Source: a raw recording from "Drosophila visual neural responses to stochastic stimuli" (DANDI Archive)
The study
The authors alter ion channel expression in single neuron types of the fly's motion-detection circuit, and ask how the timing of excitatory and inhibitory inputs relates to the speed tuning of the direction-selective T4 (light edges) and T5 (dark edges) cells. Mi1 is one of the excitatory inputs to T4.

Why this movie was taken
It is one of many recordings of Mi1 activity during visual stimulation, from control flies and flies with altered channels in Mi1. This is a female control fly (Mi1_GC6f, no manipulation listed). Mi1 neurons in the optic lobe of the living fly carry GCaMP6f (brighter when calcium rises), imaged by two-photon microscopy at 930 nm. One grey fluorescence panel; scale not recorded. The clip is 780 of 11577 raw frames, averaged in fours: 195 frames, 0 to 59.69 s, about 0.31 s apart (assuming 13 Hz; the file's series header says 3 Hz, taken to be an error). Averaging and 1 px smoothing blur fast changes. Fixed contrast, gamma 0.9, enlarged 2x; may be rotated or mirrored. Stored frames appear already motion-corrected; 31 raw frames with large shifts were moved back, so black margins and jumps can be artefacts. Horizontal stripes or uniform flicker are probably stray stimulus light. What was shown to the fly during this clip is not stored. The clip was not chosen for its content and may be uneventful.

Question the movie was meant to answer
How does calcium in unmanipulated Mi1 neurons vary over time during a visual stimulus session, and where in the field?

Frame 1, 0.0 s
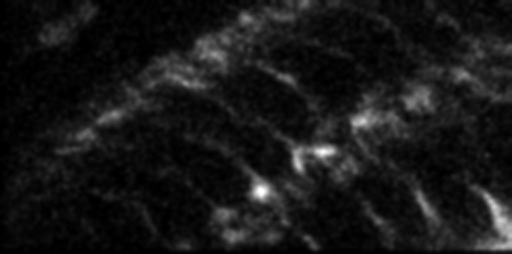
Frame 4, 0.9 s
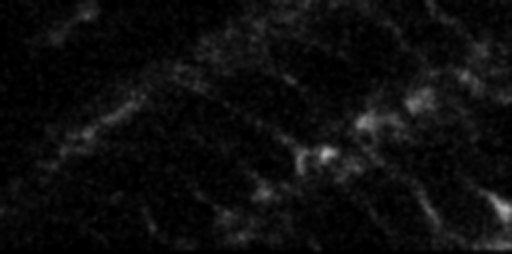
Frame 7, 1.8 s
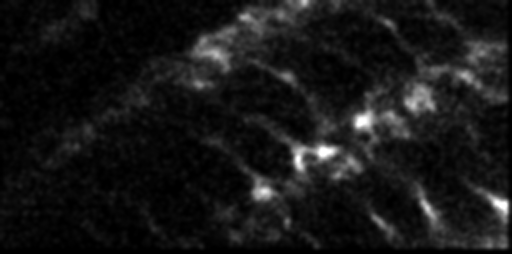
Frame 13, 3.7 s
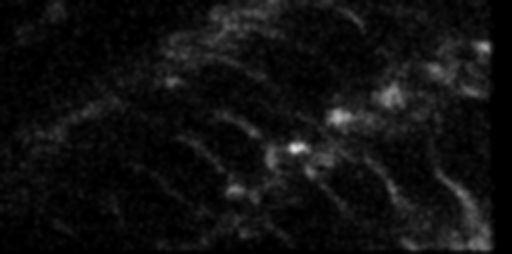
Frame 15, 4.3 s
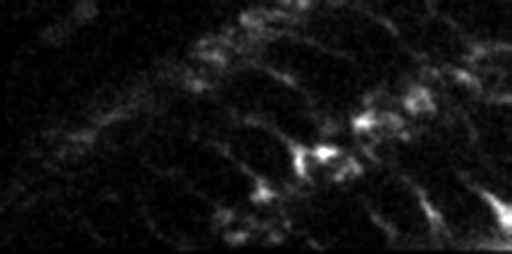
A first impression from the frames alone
Near-side Mi1 columns are paced at about ten seconds, roughly half of it raised, and the clip seems to open at the end of an earlier raised phase. The frames show six near-side raised phases, from about 5.5, 15.1, 25.5, 35.4, 45.8 and 55.5 s, with the completed ones ending near 10.2, 20.3, 30.2, 39.1 and 50.2 s. The near arbors are also bright at 0.0 s and dim by 0.9 s, about ten seconds before the fall at 10.2 s, so a seventh phase may have ended there. The timing survives brain movements, and arbor outlines hardly differ between phases, so focus is an unlikely main cause. It is known that Mi1 depolarises to light increments. That a repeating stimulus sets the pace is inference. Calcium held for seconds could reflect sustained local brightness, repeated brief stimuli or an internal state. The background names no ten-second period.

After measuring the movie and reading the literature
Neighbouring fly visual neurons alternate five-second calcium states
One group of light-responsive neurons in a fly's brain switches between about five seconds of high and five seconds of low calcium, while cells nearby do not rise with them and may dip slightly, most likely because a timed stimulus treats their parts of the visual field differently.

What could not be tested comes first: the stimulus is not stored, there is no darkness control and only 60 s of the recording was available. That a stimulus sets the pace is therefore inference.

Mi1 cells are columnar neurons of the fly medulla that depolarise to brightening and excite T4 motion detectors. In this clip one set of them switches between two calcium levels on a steady beat. Sine fits give 10.0-10.2 s in the near outer band, inner cluster and joining neurite, and the best square wave has a 10.05 s period with equal halves. On a fixed grid drawn from the same clip, six near-side regions, including a cell-body-like patch, change in the right direction at 11 of 11 testable edges. Pixels and timing chosen in one half of the clip predict the other half at r 0.64 and 0.69, and no surrogate matches. The varicosity and neurite have less exact edges, and the fall near 39-40 s is blurred by movement. The clip seems to open at the end of a raised phase, on one or two frames.

The right columns do not rise with the near side. They tend to go the other way, at 9 of 11 edges, but by only 5-13%, and this is one correlated set and below the noise threshold where tested. The dark background follows the near side at 10 of 11 edges by 14%, so some scattered fluorescence or stray light is present; it cannot explain cells that move oppositely. Motion is not correlated with the beat, and arbor pattern is nearly identical in both states. Frame averaging would not create 5 s plateaus; aliasing of a flicker is unlikely but not formally excluded.

The beat is clear in 2 of 5 other flies, one control and one overexpressing slowpoke, faint in the NaChBac fly, and not repeated in two, one of them a control. In the other positive control the edges fit nearly the same raw-frame grid with opposite sign, which may be chance.

The best explanation is a programme of alternating 5 s epochs that differ over the part of the screen these columns see. Nearest in print is PMC13211874: Mi1 shows a transient then sustained plateau during 5 s flashes in a 10 s cycle. Beyond that only the local restriction is left, and it is ordinary if the stimulus varies across space. Whether epochs differ in luminance, contrast or pattern cannot be decided here. The source paper could not be opened, so its Methods were not checked. The observation is confirmed for this clip; the finding mostly recovers experimental timing.

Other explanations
1. Spontaneous or state-driven Mi1 rhythm, about 5%. For: no stimulus record; absent in 2 of 5 movies. Against: equal 5 s halves, same period in three flies, restriction to part of the columns. Not excluded without darkness.
2. Brain motion or focus, about 2%. For: several movements in the clip, sharpness correlation -0.30. Against: shift correlations 0.06 and -0.08, pattern correlation 0.96-0.99 between states, right columns do not rise.
3. Stray light, averaging or aliasing, about 2%. For: background patch rises at 10/11 edges (ratio 1.14), and 13 Hz sampling could alias a flicker into a slow beat. Against: signal follows arbors, right columns go the other way, phase is uniform down the rows, and a square wave fits slightly better than a sine (0.70 against 0.66 near band; 0.62 against 0.55 cluster; equal, 0.56, in the neurite). Four-frame averaging hides fast flicker but would not make 5 s plateaus. Scattered or out-of-focus near-side fluorescence could explain the background.
4. Chance slow fluctuation, about 1%: 0 of 200 AR(1) and 0 of 100 random-phase surrogates.
5. Within the stimulus account, luminance against contrast or pattern epochs: undecided. Near-band SD within phases 0.0179 raised, 0.0126 low; CV 0.16 and 0.19.
Unspecified: about 2%.

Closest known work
PMC13211874 (opened): Mi1 GCaMP6f under full-field 5 s ON / 5 s OFF flashes, 10 s cycle; transient then sustained plateau, back to baseline at light-off. Same: cell, indicator, timing, held calcium. Differs: known full-field stimulus; here only part of the columns rise and the stimulus is unrecorded. Left as new: at most the local restriction and a weak, unproven opposite change next door, both ordinary if the stimulus varies across space.
PMC8967382 (opened): sustained luminance components in L1 and L3, which contact Mi1, under 10 s steps; cites strong rapid contrast adaptation in Mi1. Differs: lamina cells.
PMC11450186 (opened): 5 s periodic flashes, 4 s epochs with 4 s interleaves; shows such timing is routine. The passages read do not report Mi1.
PMC10256145 (opened): Mi1 responses to 1 s local luminance steps; shorter, no slow alternation.
PMC6884396 (opened): passages read give no Mi1 recording or 5 s epoch.

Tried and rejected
Common noise sequence across movies: largest absolute cross-correlation 0.47 at unrelated lags up to 37 s, so none shown. Free-level block model: favours ~5 s in main and rec_15982786 but runs to or near the short limit in three others and is uninformative there. Phase comparison with rec_15982786: dropped, ~46 cycles apart. Strong antiphase pixels: none with r below -0.5, but the edge count then showed weak opposite changes on the right, so the earlier 'no rhythm' wording was withdrawn. NaChBac was first called absent; the better null shows a faint component. rec_15983290 exceeds the near-10 s null but fails held-out prediction. A first run of the null and edge tests returned no output and was repeated in smaller form.

